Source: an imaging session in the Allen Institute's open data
# Deep visual cortex in a mouse that stops when the picture changes but rarely licks

By the task's own score, this mouse had all but given up. She had been trained to lick when a picture changed, and on her first day with eight unfamiliar pictures she licked in time for only 23 of 328 changes. Yet at two in five of the changes she "missed" while running, she stopped in her tracks. The four pictures that stopped her most also drove the recorded cells of her deep visual cortex hardest, although response size alone did not explain the stops.

The cells held two further surprises. The four most active neurons did not tire of a repeated picture but responded more as it recurred. And in this almost constantly running mouse, the direction in which the eye pointed explained far more of the cells' variability than speed or pupil size did.

## The circuit and the experiment

Primary visual cortex is the first cortical stage of vision. Each of its excitatory neurons responds to particular patterns in a small part of the visual field. This recording followed 155 of them, 375 micrometres below the surface, in a 134-day-old female mouse. That depth is near the top of layer 5, an output layer known to project to other cortical areas, the striatum and the superior colliculus. Neither the layer nor the targets of these particular cells were verified.

The cells made GCaMP6f, a protein that brightens with the calcium that enters during firing, and were imaged 31 times a second. Below, "activity" means the summed size of calcium events, a rough stand-in for firing that favours bursts and misses small responses. "Fluorescence" means a cell's brightness with the glow of surrounding fibres removed.

For an hour, a natural picture flashed for a quarter of a second every three quarters of a second. It repeated, then changed to another, and a prompt lick earned water. About one flash in twenty was omitted. Five minutes of grey screen came before and after the task, and a short film was played ten times at the end. The mouse was head-fixed on a wheel and ran for 86% of the task, at a median of 29 cm/s.

The basic picture code was sparse and accurate. Eighty-nine cells were clearly picture-driven, and in 61 of them no second picture evoked even half the activity of the best. Most of the remaining cells had weak but detectable preferences. About ten cells produced an event on a change, and four on a repeat. Changes evoked 2.1 times the activity of repeats, or 1.35 times by fluorescence. The population identified the new picture on 97% of held-out changes.

## Many missed changes were seen

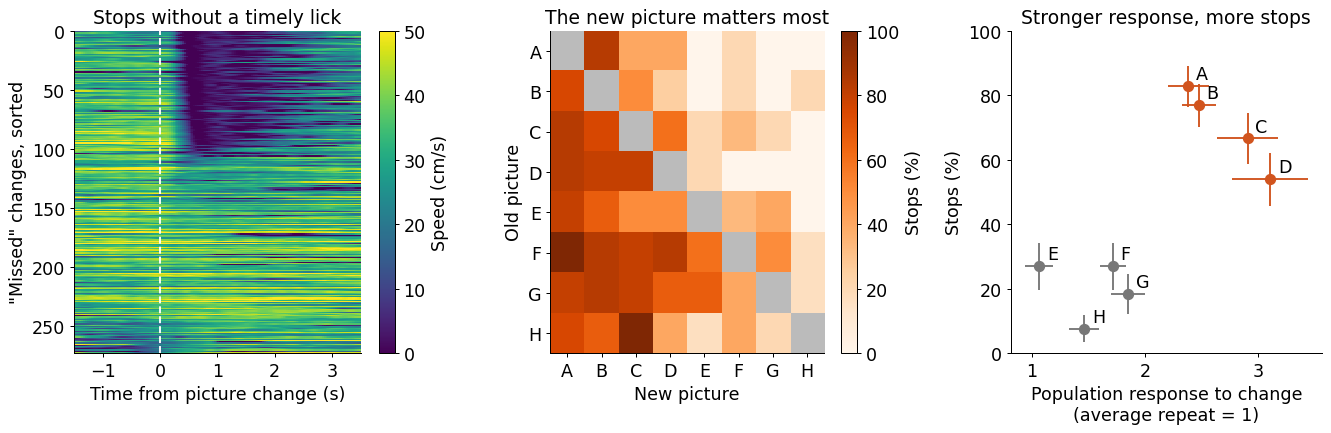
On 109 of the 273 misses that began with the mouse running, her speed fell by more than half (left). That is 40%, against 5% for repeated flashes and 2 of 41 sham changes. The reaction was nearly all-or-none. Slowing began about 0.15 s after the new picture appeared, speed had halved by 0.34 s, and she was typically running again after 1.9 s. In 91 of these 109 stops, no lick followed within three seconds.

The reaction did not habituate. Stops rose from 30% of misses in the first quarter of the hour to 50% in the last. All 20 successful licks made from a run also came with a stop, and her licks were late, at a median of 0.65 s against a deadline of 0.75 s.

Whether she stopped depended strongly on the new picture, and less on the old one (middle, with pictures lettered by their stopping power). Picture A stopped her 83% of the time and picture H only 8%, and the picture-by-picture pattern was alike in the two halves of the session (correlation 0.89). A change from one of the four weak pictures to one of the four strong ones stopped her on 73% of occasions. The reverse changes, between the very same pictures, did so on 10%. Of her 23 successful licks, 21 were for strong pictures.

Detection was therefore much better than licking suggested. The stop could be the first step of the trained response, abandoned before the lick, or an untrained reaction to something striking. This session cannot tell the two apart.

## Stops come with larger responses, but size is not enough

The cells identified the new picture almost perfectly whether the mouse stopped or ran on, on 98% and 95% of those changes. What differed was how much they fired. About 13 cells were active on changes that stopped her, and eight on changes that did not. The four strong pictures evoked the four largest population responses (right; correlation across the eight pictures 0.73, of borderline significance). Even for the same pair of pictures, activity was 37% higher when she stopped (p = 0.001).

Omissions provided a separate test. The gap itself did not stop her (3%). But the unchanged picture that followed it evoked 1.5 times the usual activity, and stopped her on 14% of occasions instead of 5%. A larger response without any change of picture thus came with more false alarms.

This fits a published model of the task, in which synapses weaken with repetition and a change is detected as a surge through rested synapses (Hu and colleagues, 2021, PLoS Computational Biology). That model also partly reproduces the lopsided detection of changes seen in licking mice. My guess is that a downstream target of layer 5, perhaps the superior colliculus, halts running when a surge across far more cells than these is large enough.

A surge in the recorded cells was not sufficient. Among flashes that evoked more than twice the usual activity, changes stopped her 57% of the time and ordinary repeats only 8%. Among the four strong pictures, response size ranked in the opposite order to stopping. Counting only changes she ran through, the correlation across pictures fell to 0.53 and was not significant. The 37% difference was only 14% by fluorescence, also not significant.

The brain also began to shift with the braking movement at about 0.11 s, while the calcium signal was still rising. Part of the extra activity could therefore accompany the stop without causing it. The surge at a change does not itself need a stop, since it was still nearly twofold when she kept running.

## Fast cells fade, and a few slow cells build

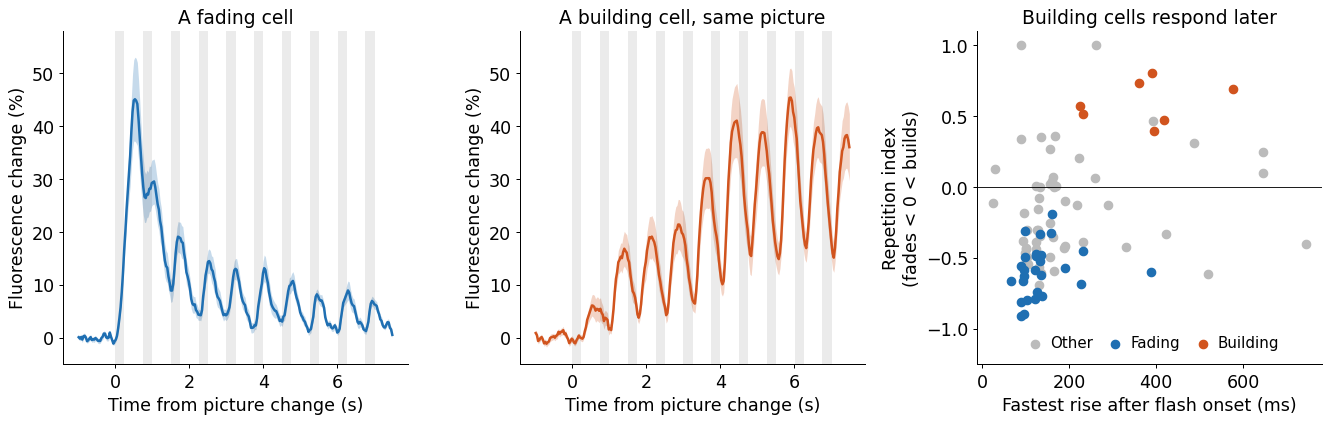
Twenty-eight of the 89 picture-driven cells faded significantly as their preferred picture repeated. By the fifth to tenth flash, their median activity was 26% of that on the first, and their rise in fluorescence about half. Fifteen cells faded even in mean fluorescence, where leftover calcium hides a decline.

Seven cells did the opposite, growing 2.3- to 9-fold. The two cells shown preferred the same picture and were recorded during the same flashes (grey bars). One fell from a peak fluorescence change of 45% on the first flash to 7% on the tenth. The other climbed from 6% to 41% by the sixth.

The seven building cells included the four most active cells in the field and supplied 27% of all activity during the task. Four of the seven clearly built up even when the mouse ran steadily with her eye still, so recovery from a stop does not explain them. Two fired too rarely to tell. In the most active cell of all, the build-up may be a by-product of stopping. It was silent on all 24 first flashes that stopped her, but on the 12 she ran through it averaged as much as on later flashes.

The two groups also kept different time within each flash (right; the index compares late flashes with the first). Fading cells rose fastest about 130 ms after the picture appeared. Building cells did so at about 390 ms, and five of the seven only after the picture had gone. Across all 89 cells, later responses went with less fading (rank correlation 0.44). A single omitted flash pushed both groups back toward their starting state. On the next flash, fading cells rebounded to a median of 2.7 times their usual activity (1.4 times by fluorescence), while building cells dropped to about half.

The circuit thus carries an early signal that a picture is new and, in a few cells, a later signal that it keeps recurring. In layer 2/3, opposite forms of adaptation have been traced to the balance between parvalbumin and somatostatin inhibitory cells (Heintz and colleagues, 2022, Nature Communications). A similar arrangement could work here, with fading cells recruiting inhibition that holds the building cells down until it wanes. That is a guess. The indicator also exaggerates bursts and adds up calcium across flashes, so the growth in spikes may be smaller than the growth measured.

## Eye position predicts both the responses and the stops

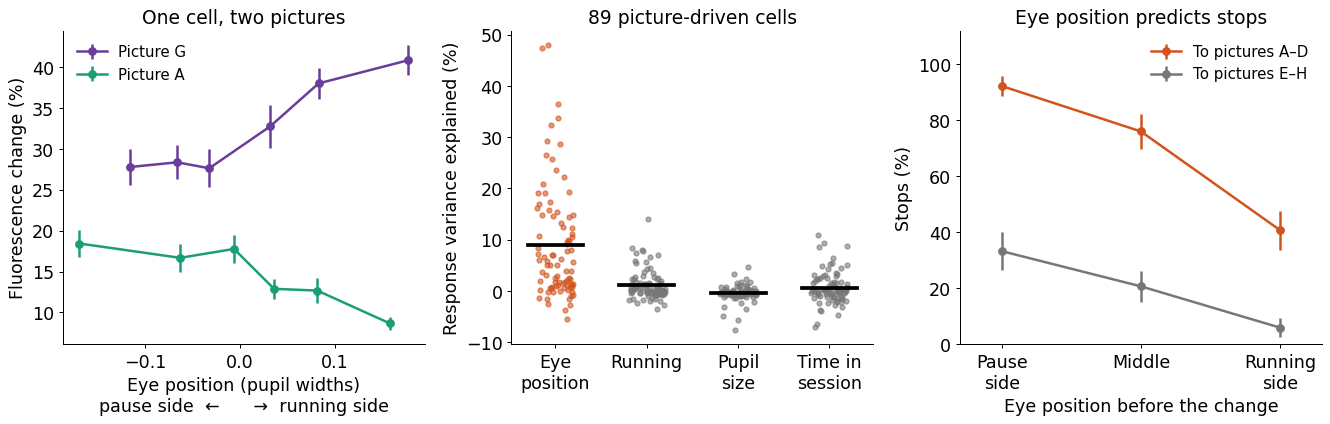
The eye made about 770 rapid horizontal jumps, or saccades, during the task, typically a fifth of a pupil width in size. It tended to jump one way when the mouse paused and back as she sped up. I call these directions the pause side and the running side. Even during steady running, the eye rested at a range of positions between them.

That position explained, on average, 9% of the flash-to-flash variance in a cell's fluorescence response to its preferred picture, and up to 48% (middle; held-out flashes). Running explained a further 1%, and pupil size nothing, though the mouse was seldom at rest. In 56 of the 89 cells, the effect survived during running without saccades, with brain motion, speed, pupil and time accounted for. Their response in the worst third of eye positions was typically 31% of that in the best third.

The cells disagreed about where the eye should be: 24 favoured the pause side, 21 the running side and 11 the middle. Of seven cells with clear effects for more than one picture, three favoured opposite sides for different pictures (left). A general change in arousal would not do that. The probable mechanism is simply that the eye slides each cell's receptive field onto a different part of the scene. Some of what looks like noise in these neurons would then be a faithful response to a shifted image.

Eye position before a change also predicted behaviour (right). The mouse stopped for 64% of changes with her eye toward the pause side, and 23% with it toward the running side. This held after allowing for picture pair, speed, pupil size and time since her last pause. The population response was larger on the pause side too. Allowing for eye position and these other state measures weakened the trial-by-trial link between activity and stopping, from a correlation of 0.23 to 0.15. The eye may have set how well she saw the change, or it may only have revealed her readiness to stop. Stops on ordinary repeats were also more common on the pause side, at 7% against 4%.

## Preferences mostly hold while strength drifts

Although the pictures were unfamiliar, 73 of the 89 cells preferred the same one in both halves of the hour. Interleaved sets of trials, which differ only by chance, gave 79. Between the first and last quarters, agreement was 58 cells against 75 for interleaved trials, so some drift was real. A shift of the eye was at least as disruptive as the passage of time: 56 cells kept their favourite between the outer thirds of eye position, and 59 between the first and last thirds of the hour.

Response strength was less stable. From the first quarter to the last, activity for the preferred picture more than halved in 29 cells and more than doubled in 15, against about seven each for interleaved trials. The population code tolerated this. A readout of fluorescence based on the first 12 minutes named the picture on 94% of flashes in the next 12 minutes, and on 91% in the last 12.

The earliest responses were the largest. The first two series of flashes of each picture, all within about three minutes, evoked 35–40% more than series after the tenth. Novel pictures are known to drive upper-layer excitatory cells more than familiar ones (Garrett and colleagues, 2020, eLife), and this may be the start of that decline. Without familiar pictures for comparison, it cannot be separated from settling into the task. The slow changes are also uncertain, because the pupil widened by 15% and the tissue drifted slightly.

## On a blank screen, activity follows saccades

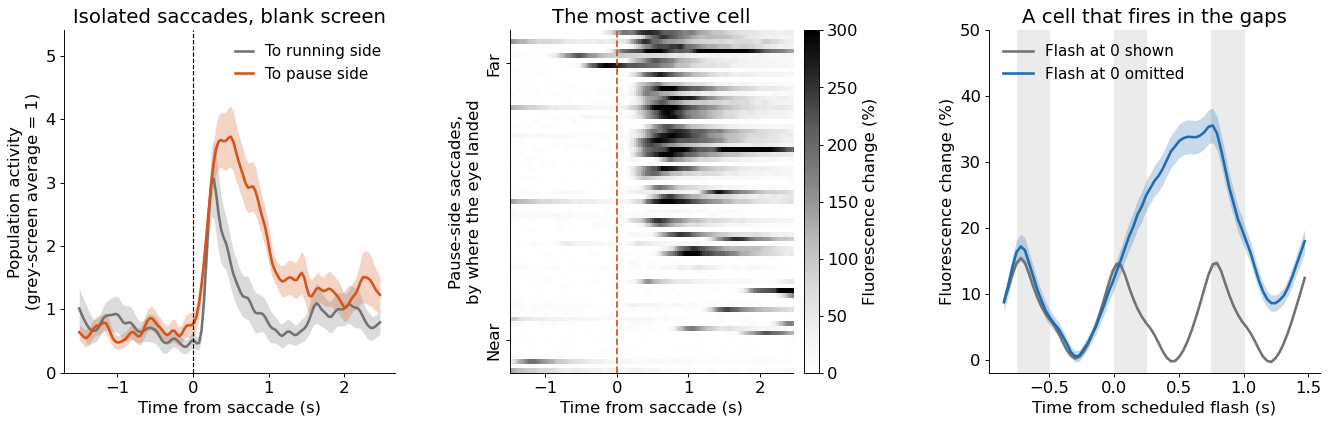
With only grey to look at, the median cell kept 38% of its task activity. Four cells, three of them building cells, supplied 43% of the total. Cells that were busy during the task tended to be busy on grey (rank correlation 0.41). But cells that shared a favourite picture showed no special tendency to fire together: their fluorescence correlated as weakly as that of other pairs, below 0.02 on average. Ten minutes of sparse activity could have hidden weak groupings.

The clearest structure came from the eye. When it had been still for two seconds, a saccade in either direction was followed by a surge of population activity, starting at about 0.15 s (left). Activity rose 4.9-fold after 46 such saccades toward the pause side, reaching roughly the level evoked by a picture change. It rose 4.0-fold, more briefly and to a lower level, after 35 toward the running side. The response remained when the mouse kept running through the saccade, and was absent in 16 pauses without one. During the task, only pause-side saccades brought a clear net rise.

The advantage of the pause side on grey came largely from the most active cell in the field (middle). Of its 37 large bursts on grey, which more than doubled its brightness, 29 followed a pause-side saccade, where chance would give about three. Without this cell, the population still responded three- to fourfold, and about equally in the two directions.

Mouse visual cortex is known to receive a non-visual saccade signal from the pulvinar, a nucleus of the thalamus. It favours different directions in different cells, and its influence is greater in deep layers (Miura and Scanziani, 2022, Nature). That input may be at work here. However, the bursting cell cared about where the eye landed, which the rest of the population did not. It burst after 27 of the 34 saccades that ended farthest toward the pause side, and after 7 of the other 35. For this cell a visual cause, such as the edge of the screen entering its receptive field, fits at least as well. Either way, half of all this "spontaneous" activity fell within a second after a saccade, in a quarter of the time.

## An omission cell that need not predict anything

The population as a whole did not respond to omitted flashes. Two cells clearly did, and the stronger one reached a fluorescence change of about 35% during the gap (right). Its activity then was about 12 times its level on the long grey screen, which makes it look like a detector of broken expectations.

Its timing suggests something simpler. On ordinary repeats, too, it began to fire about 0.35 s after a picture vanished, and the next flash cut it off. An omission merely let the same ramp continue. The size of the gap response also depended on which picture had just been shown, ranging from 11% to 50%. The likely mechanism is a slow rebound from inhibition by the picture, which requires no expectation of the next one.

## What the session adds up to

Eight pictures probe only part of this circuit. Of the 66 cells they failed to drive clearly, 37 followed the closing film reliably in their fluorescence, so many quiet cells had probably just lacked the right stimulus.

Within that limit, these deep neurons reported each new picture accurately whatever the mouse did about it. A fast group marked its arrival, a small slow group marked its recurrence, and the eye's position predicted how strongly many cells responded. Larger surges at a change went, loosely, with a reaction that licks alone would have concealed. Whether the surge causes that reaction would take an experiment that silences or stimulates these cells, in more than one mouse.

